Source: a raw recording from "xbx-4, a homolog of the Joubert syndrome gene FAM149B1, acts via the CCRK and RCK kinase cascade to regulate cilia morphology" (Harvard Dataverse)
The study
The authors film GFP-tagged XBX-4, the worm homolog of the Joubert syndrome protein FAM149B1, in sensory cilia of live wild-type and dyf-18 mutant worms (DYF-18 is the CCRK kinase). Movies were collected for kymographs and particle velocity measurements. All recordings were deposited, including those filed as not moving or discarded; which group this one belongs to is not stated.

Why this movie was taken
It is one of several wild-type recordings of the tail, at the cilia of the phasmid sensory neurons. Grey is XBX-4::GFP, expressed from the xbx-4 promoter (promoter and tag order inferred from the file name). Dendrites and tissue autofluorescence may also be visible; no structures are labelled. Single focal plane, one channel (488 nm), 310 frames about 0.301 s apart, 0 to 92.9 s; 512 x 512 px, 0.133 µm per pixel (field about 68 µm). No stimulus is recorded; age, immobilisation and body orientation are unknown. Light smoothing, fixed contrast with gamma 0.5 (brightest spots may clip), no bleach correction. The stack was probably motion-aligned, so shifting black edges and whole-image jumps or rotations can be artefacts.

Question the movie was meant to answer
Where is XBX-4::GFP in wild-type phasmid cilia, and do any particles of it move along them, in which direction and how fast?

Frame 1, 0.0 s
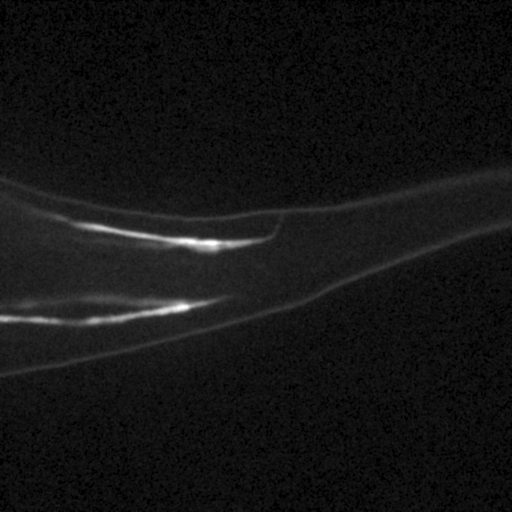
The tail's phasmid neurons, PHA and PHB, form a pair on each side of the body. Each sends a dendrite posteriorly that ends in a cilium, and the paired cilia sit in a glial channel that opens through the cuticle and lets them sample chemicals. Cilia cannot make protein, so in C. elegans kinesin-2 motors carry IFT trains outward at roughly 0.7 to 1.3 µm/s and dynein-2 brings them back. Human FAM149B1 loss disturbs ciliary length and IFT, so the movie asks whether XBX-4 itself travels with such trains or stays in place.

At the start, XBX-4::GFP already fills long stretches of dendrite in both bundles. It is brightest in swellings near the dendrite ends, probably the ciliary bases and periciliary membrane, and continues past them for about 6 to 7 µm, a plausible length for phasmid cilia, fading toward the tips. The fainter strand beside each main dendrite is probably the partner neuron, partly out of focus. The faint hook reaching the body surface may be the cuticle-lined pore or thin ciliary tips; it is about as dim as the cuticle outline. The dendritic signal looks fairly continuous, suggesting a large diffuse or membrane-associated pool that could mask faint particles. One frame cannot show motion.

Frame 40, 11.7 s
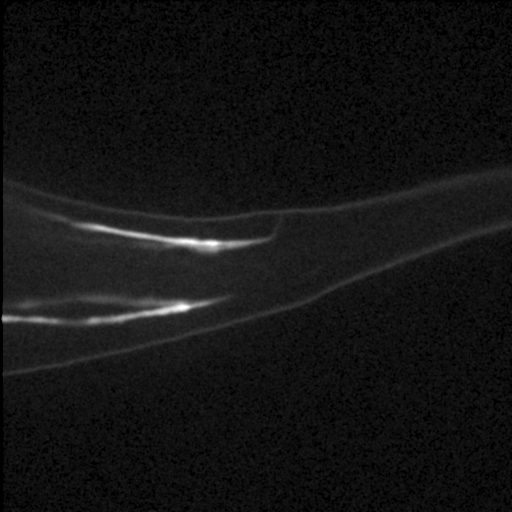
XBX-4::GFP keeps the same layout over these 12 s, but a small part of it is already moving along the cilium that ends in the hook. Faint bands, only several percent above the local signal, run from the base toward the tip; the clearest crosses the outer 4 µm between 0 and about 4 s, at roughly 1 µm/s. That is the direction and speed expected of cargo on kinesin-2-driven IFT trains, though no IFT protein is labelled here. The dendrites show no such movement, and none can be resolved in the opposite cilium.

The swellings at the presumed ciliary bases stay the brightest sites, and the uneven stretches along the dendrites stay put, so they are probably differences in thickness or focus, or anchored protein, rather than travelling cargo.

The brightness is not quite steady. The swelling beside the hook and its cilium lose a little over a tenth of their signal while the opposite base loses none. Such uneven loss fits a slow drift in focus or tilt better than loss of protein or bleaching alone.

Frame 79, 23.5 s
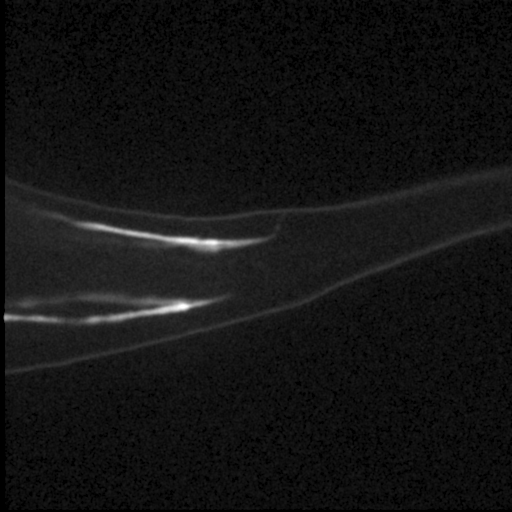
XBX-4::GFP keeps the same layout: the presumed ciliary bases remain its main reservoirs, the cilia fade toward their tips, and the uneven stretches of dendrite stay fixed relative to the bases. After 23 s this favours stable differences in dendrite shape, focus or anchored protein over moving cargo there.

Within the hook-side cilium the moving fraction is harder to read than before. Some bands still run toward the tip and others seem to return toward the base at about 1 µm/s, as dynein-2-driven trains would, but the return movement is too weak to be sure of. Over the first 23 s together, tipward movement remains clear.

Dimming continues but is patchy. The swelling beside the hook has lost about a sixth of its signal, while the opposite base has not dimmed at all, so uniform photobleaching cannot explain it; a slow tilt or focus drift probably does, perhaps with some bleaching.

The faint hook looks broken in this view, with a small brighter spot just past the bend that is absent from the views before and after. Noise or a slight focus change explains it, and it cannot be followed as a particle. The hook adds about 3 to 4 µm to a cilium already about 7 µm long, so its outer part is probably pore lining.

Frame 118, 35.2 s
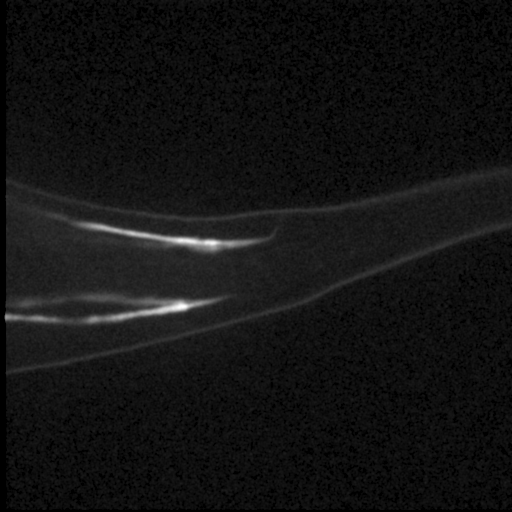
XBX-4::GFP moves toward the tip again in the hook-side cilium. A brighter band crosses its outer 4 µm between about 24 and 29 s, and a dimmer gap follows the same course from 29 to 34 s, both at about 0.7 µm/s. The bands are faint against a large stationary or diffusing pool, so this pool probably holds most of the ciliary protein. Over the 35 s so far tipward movement stands out, and return movement is at most hinted at.

The presumed ciliary bases remain brightest, the cilia keep their taper, and the dendrite pattern does not advance or retreat. The swelling beside the hook goes on dimming, now by about a quarter since the start, while the opposite base holds its brightness, so the slow tilt or focus drift continues.

The spot seen in the hook at 23.5 s did not last. The part of the hook nearest the cilium runs smoothly on from it around the bend, which fits a thin ciliary tip entering the pore; the fainter outer part could still be pore lining. The fade toward the tips need not mean exclusion: worm phasmid cilia narrow distally, where doublet microtubules give way to singlets, and defocus would add to this.

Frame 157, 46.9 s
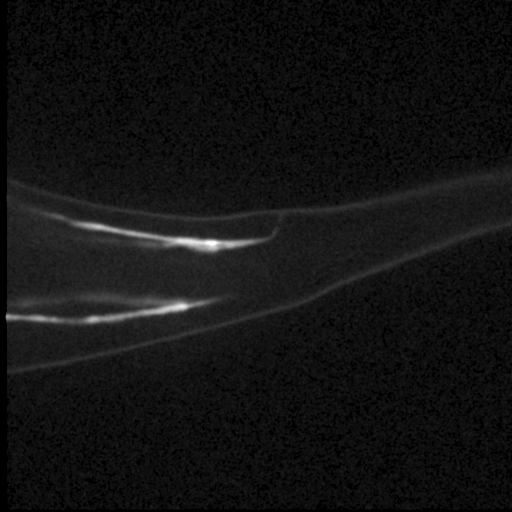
The tail abruptly tilts or changes focus at about 46.7 s, bringing other parts of the phasmid neurons into view. Until then XBX-4::GFP keeps its layout while the slow drift continues; by 46 s the swelling beside the hook had lost about a third of its signal and the opposite base none. Then, within about 0.6 s, this swelling brightens by half, a second dendrite beside it sharpens and converges on it, and the opposite base and cilium tip dim by about a quarter or more. Stretches of dendrite farther from the bases brighten on both sides. Such opposite, simultaneous changes fit a tilt; transport would advance along one cilium. The rebound also shows that the earlier dimming was not mainly loss of protein.

The shift reveals anatomy. Two dendrites meeting at one swelling fit PHA and PHB, so this swelling probably holds two ciliary bases side by side, and its added brightness need not mean XBX-4 accumulated. The hook now runs from the cilium to the cuticle, as expected of the phasmid opening, though thin ciliary tips and pore lining remain indistinguishable. The apparent shortening of the other cilium is likewise probably focus, not disassembly.

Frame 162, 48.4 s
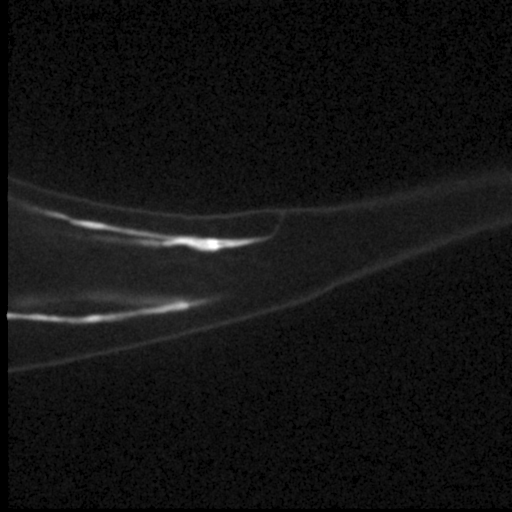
The tail makes a second abrupt tilt or focus change, so XBX-4::GFP appears to rearrange while each neuron probably keeps its protein where it was. After the first shift the view holds still for about 1 s; then, around 48.2 s, the second dendrite jumps in brightness by about a quarter, the main dendrite thins and dims just before the swelling, and the opposite base loses nearly a third of its remaining signal. Two quick steps suggest brief twitches or slips of the animal rather than a steady roll. Simultaneous change along whole stretches fits cells crossing the focal plane, not cargo moving along them.

The join now looks like an elongated, two-part swelling. The fainter part lies about 4 µm before the brightest point, perhaps where the dendrites overlap or where one base sits slightly behind the other.

The step makes this 1.5 s interval unsuitable for following the faint tipward bands seen earlier in the hook-side cilium. The bright stretch of dendrite keeps its distance from the base while it brightens, so focus contributes to how bright it looks, and it is not travelling.

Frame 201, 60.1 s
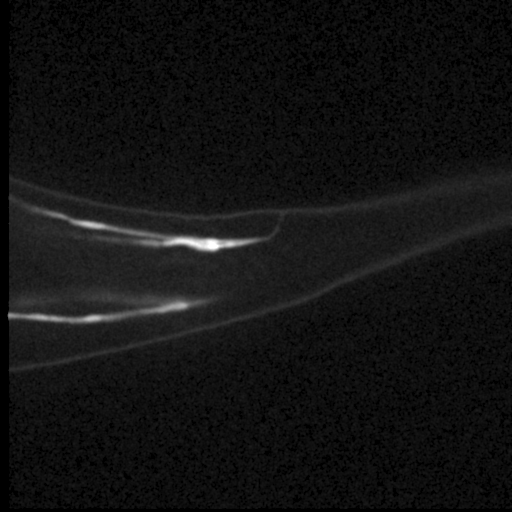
XBX-4::GFP settles into a steady layout as the tail comes to rest in its new position, by about 49.5 s. The second dendrite stays in view beside its partner and the opposite cilium stays dim at its tip, with only slow drift afterwards.

The two-part swelling now looks like fixed anatomy: its fainter part stays about 4 µm before the brightest point for nearly 12 s, whereas cargo moving at typical IFT speeds would have covered 8 to 15 µm. The second dendrite runs into this fainter part, which supports dendrite overlap or a second base set slightly behind the first. The bright dendritic stretch, about 16 µm from the base, is equally stationary.

These bright sites are therefore not travelling particles, but XBX-4 may exchange through them. In the hook-side cilium one faint band appears to cross the outer 4 µm between about 49 and 55 s, moving tipward at roughly 0.75 µm/s. By itself it is near the limit of detection, and over these 12 s neither direction clearly dominates.

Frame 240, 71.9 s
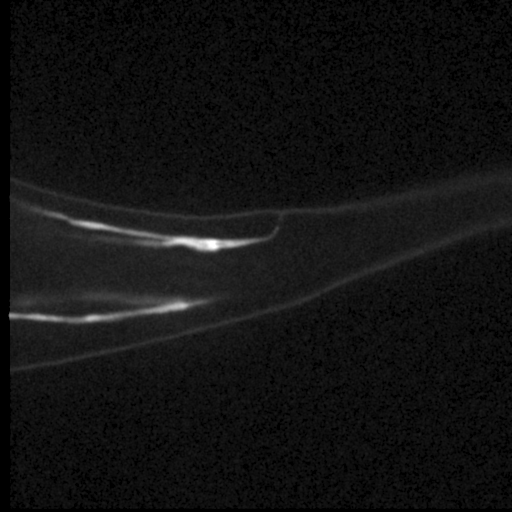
XBX-4::GFP sends its clearest single band along the hook-side cilium here: it crosses the outer 4 µm between about 59 and 63 s, toward the tip, at roughly 0.95 µm/s. That is within the range of worm IFT trains and far too orderly for diffusion or focus flicker, which would not carry a signal steadily in one direction. It suggests that a minority of XBX-4 rides on trains while the rest stays anchored or diffuses.

The two-part swelling, the bright dendritic stretch about 16 µm before it and the opposite ciliary base all keep their places. The animal is not quite still, however: the second dendrite loses nearly a fifth of its brightness while the opposite base gains about as much. This steady, opposite trend is a slow partial reversal of the earlier tilt.

The opposite cilium still fades out about 4 µm past its base, and its tip neither advances nor retracts. A stable end fits a cilium leaving the focal plane better than one that is disassembling. No movement can be resolved in that cilium, but its dimness would hide weak bands.

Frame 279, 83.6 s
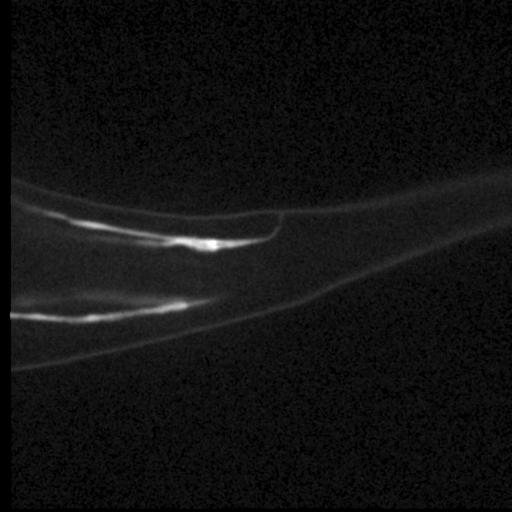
XBX-4::GFP continues to move tipward in the hook-side cilium. A band crosses the outer 4 µm at about 73 to 76 s, at roughly 1.3 µm/s, and another leaves the region of the base at about 77 s and covers 3 to 4 µm by 84 s, at only 0.5 µm/s. Pooled since the tail settled, movement averages 0.3 to 0.4 µm/s near the base and about 0.6 to 0.7 µm/s farther out. Worm IFT behaves similarly: near the transition zone trains move at about 0.5 µm/s, then accelerate to over 1 µm/s [PMC9300729] as kinesin-II hands over to OSM-3.

The two-part swelling, the bright dendritic stretch and the opposite ciliary base keep their places, and the hook varies only within its usual flicker. A single bright spot at 81.8 s lies outside the animal and is gone in the next view, so it is probably a detector event; a lone spot in one view is weak evidence for a particle.

In worm sensory neurons, core IFT proteins usually concentrate at the ciliary base and axoneme, with much less in the dendrite. XBX-4 is abundant along the dendrites, where nothing is seen to move, so much of it is probably not bound to trains, although transgene overexpression could exaggerate this pool.

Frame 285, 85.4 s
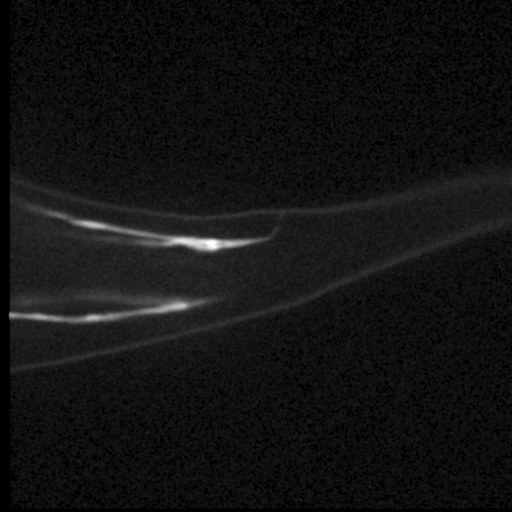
XBX-4::GFP keeps its distribution in the dendrites, presumed ciliary bases and cilia; only the faint hook beyond one cilium varies, and no more than usual. Its brighter inner piece, just past the bend, ends at about the same place in nearly every view, and a gap between it and the outer 2 µm comes and goes several times in these 2 s. The break at 85.4 s is therefore flicker, not a tip retracting or protein leaving; the view is also slightly softer, as a small focus change would make it.

The constant position of the inner piece suggests fixed structure. It runs smoothly on from the cilium, so it is probably the thin ciliary tip entering the pore, while the fainter outer part, about as bright as the cuticle, could be pore lining. A travelling particle would not stop at one place.

The interval is too short to follow a new band along the cilium.

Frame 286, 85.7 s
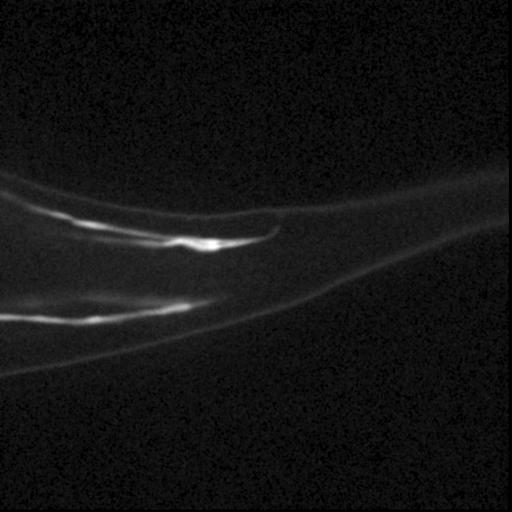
The tail makes a quick movement, carrying the phasmid neurons with it, while XBX-4::GFP keeps its distribution within them. Between these two views the animal shifts by about 1.7 µm, judging from the realignment, and the opposite bundle slides about 0.3 µm tailward and slightly away from the bundle with the hook. A whole-image translation cannot create an offset between the two sides, so a slight bend or roll is likely, perhaps from a muscle twitch, although image rotation could contribute.

The focal plane changes at the same moment. The second dendrite brightens by more than a third, the main dendrite beside it dims by a tenth and the outer hook fades, changes in the same sense as those near 47 to 48 s. The join of the two dendrites also looks more kinked, as expected if the neurons turn in the focal plane.

The bright dendritic stretch still lies about 16 µm from its base, so the protein moved with the cell rather than along it. The offset alone would be within IFT speed; what rules out transport is that base, cilium and dendrite move together.

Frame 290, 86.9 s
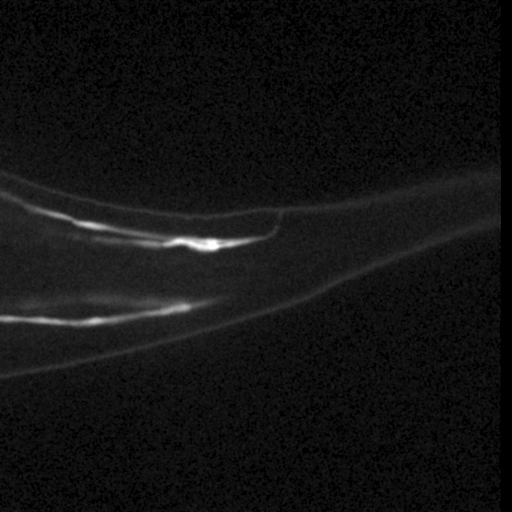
The tail eases out of its quick movement, and the phasmid neurons keep XBX-4::GFP where it was. The realignment suggests roughly another 1 µm of drift, spread over 1.2 s rather than taken as one step. The two bundles keep the offset they gained at 85.7 s and separate slightly more, so the bend or roll has not sprung back; the second dendrite continues to brighten and the opposite base to dim, as the same tilt is completed.

The outer hook stays visible in most views but about a quarter fainter than before the movement, with its usual flicker. A lasting loss that begins with the tilt fits a thin structure lying slightly out of focus, not a tip that shortened or protein that left. Whether the outer hook is thin cilium or pore lining is still open.

The two-part swelling and the dendritic stretch 16 µm before the base stay fixed. The interval is too short and too disturbed to follow a band along either cilium.

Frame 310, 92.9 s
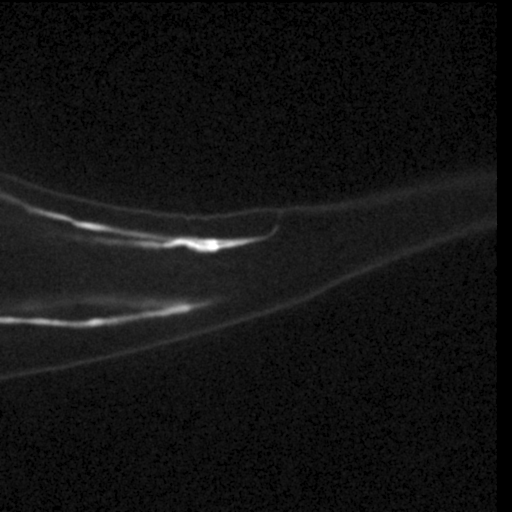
XBX-4::GFP ends the movie with the same layout. The tail drifts only about another 0.5 µm, and both bundles keep the relative position they gained earlier. The two-part swelling, the bright dendritic stretches and the fading cilia do not advance or retreat, and the outer hook stays somewhat dimmer than before the movement. These 6 s are too short to judge transport by themselves.

Across 93 s, XBX-4 lies along the dendrites, most strongly near the presumed ciliary bases, and at falling levels in the cilia. A small fraction moves toward the tip in the hook-side cilium, at about 0.5 µm/s on average, slower near the base and 0.7 to 1 µm/s for most bands farther out, as cargo of kinesin-2-driven IFT would. Return movement is only hinted at, and none is resolved in the opposite cilium, where bands this weak could be missed. Most of the protein appears anchored or diffusing.

The large changes in brightness came from tilt and focus: the swelling beside the hook fell by a third, then doubled within 2 s. Its brightness therefore says little about turnover there.

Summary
PHA and PHB sense chemicals through paired cilia at the ends of their dendrites. Cilia import their proteins, and in worms kinesin-2 and dynein-2 carry IFT trains along them. From 0 to 92.9 s, XBX-4::GFP fills the dendrites, is brightest in swellings at the presumed ciliary bases, and fades along cilia visible for about 6 to 7 µm. Within this standing pattern a small fraction moves: faint bands run from base to tip along the cilium that ends in the hook, both before and after the tail shifted.

The large changes in brightness came from the tail. A slow drift dimmed the swelling beside the hook by a third over 46 s while the opposite base held steady. Two abrupt tilts or focus changes, at about 46.7 and 48.2 s, brought a second dendrite into view and dimmed the opposite cilium; the view settled by about 49.5 s, then slowly and partly reverted. A quick movement at 85.7 s offset the two bundles by about 0.3 µm. Throughout, the bright dendritic stretches kept their distance from the bases.

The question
XBX-4::GFP lies along the dendrites, most strongly near the presumed ciliary bases, and at decreasing levels in the cilia (0.0, 35.2, 60.1 and 92.9 s). The bases are inferred from anatomy, since nothing marks the transition zone, and clipping of the brightest points prevents exact comparison.

Some of it moves. In the hook-side cilium, bands several percent above the local signal travel tipward at about 0.5 µm/s on average: 0.3 to 0.4 µm/s near the base and 0.6 to 0.7 µm/s farther out, with single bands mostly at 0.7 to 1 µm/s (for example 0 to 4, 24 to 29 and 59 to 63 s). The same analysis finds no movement in the dendrites, and three other wild-type recordings show the same tipward bias at 0.4 to 0.8 µm/s. This fits cargo of anterograde IFT, though no IFT protein was imaged with it. Return movement at about 1 µm/s is hinted at around 12 to 24 s but not established. In the opposite cilium none is resolved; bands of 3% or less would be missed. The average hides band-to-band variation, and paired PHA and PHB cilia may overlap.

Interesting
1. XBX-4 moves slowly near the base and faster farther out. In phasmid cilia, IFT also starts at about 0.5 µm/s near the transition zone and accelerates beyond 1 µm/s [PMC9300729], as kinesin-II hands over to OSM-3. I am confident of the direction, less of the acceleration. Two-colour imaging with an IFT protein, and kinesin mutants, would test it.

2. Bright dendritic stretches stay about 16 µm before one base and 12 µm before the other for 93 s. Their brightness changes with tilt, so focus contributes; varicosities or anchored XBX-4 remain possible. A cytosolic or membrane marker and photobleaching would separate these.

3. The brightest swelling has two parts about 4 µm apart, with a second dendrite joining the fainter part (60.1 and 92.9 s). PHA and PHB may have staggered bases, or their dendrites may simply overlap. Cell-specific labels with a transition-zone marker would tell.

4. A faint hook links one cilium to the cuticle. Its brighter inner piece is probably the ciliary tip; its outer 2 µm flickers, and dimmed by about a quarter after the 85.7 s movement. It could be distal cilium or autofluorescent pore lining. An axonemal marker and non-transgenic worms imaged identically would distinguish them.

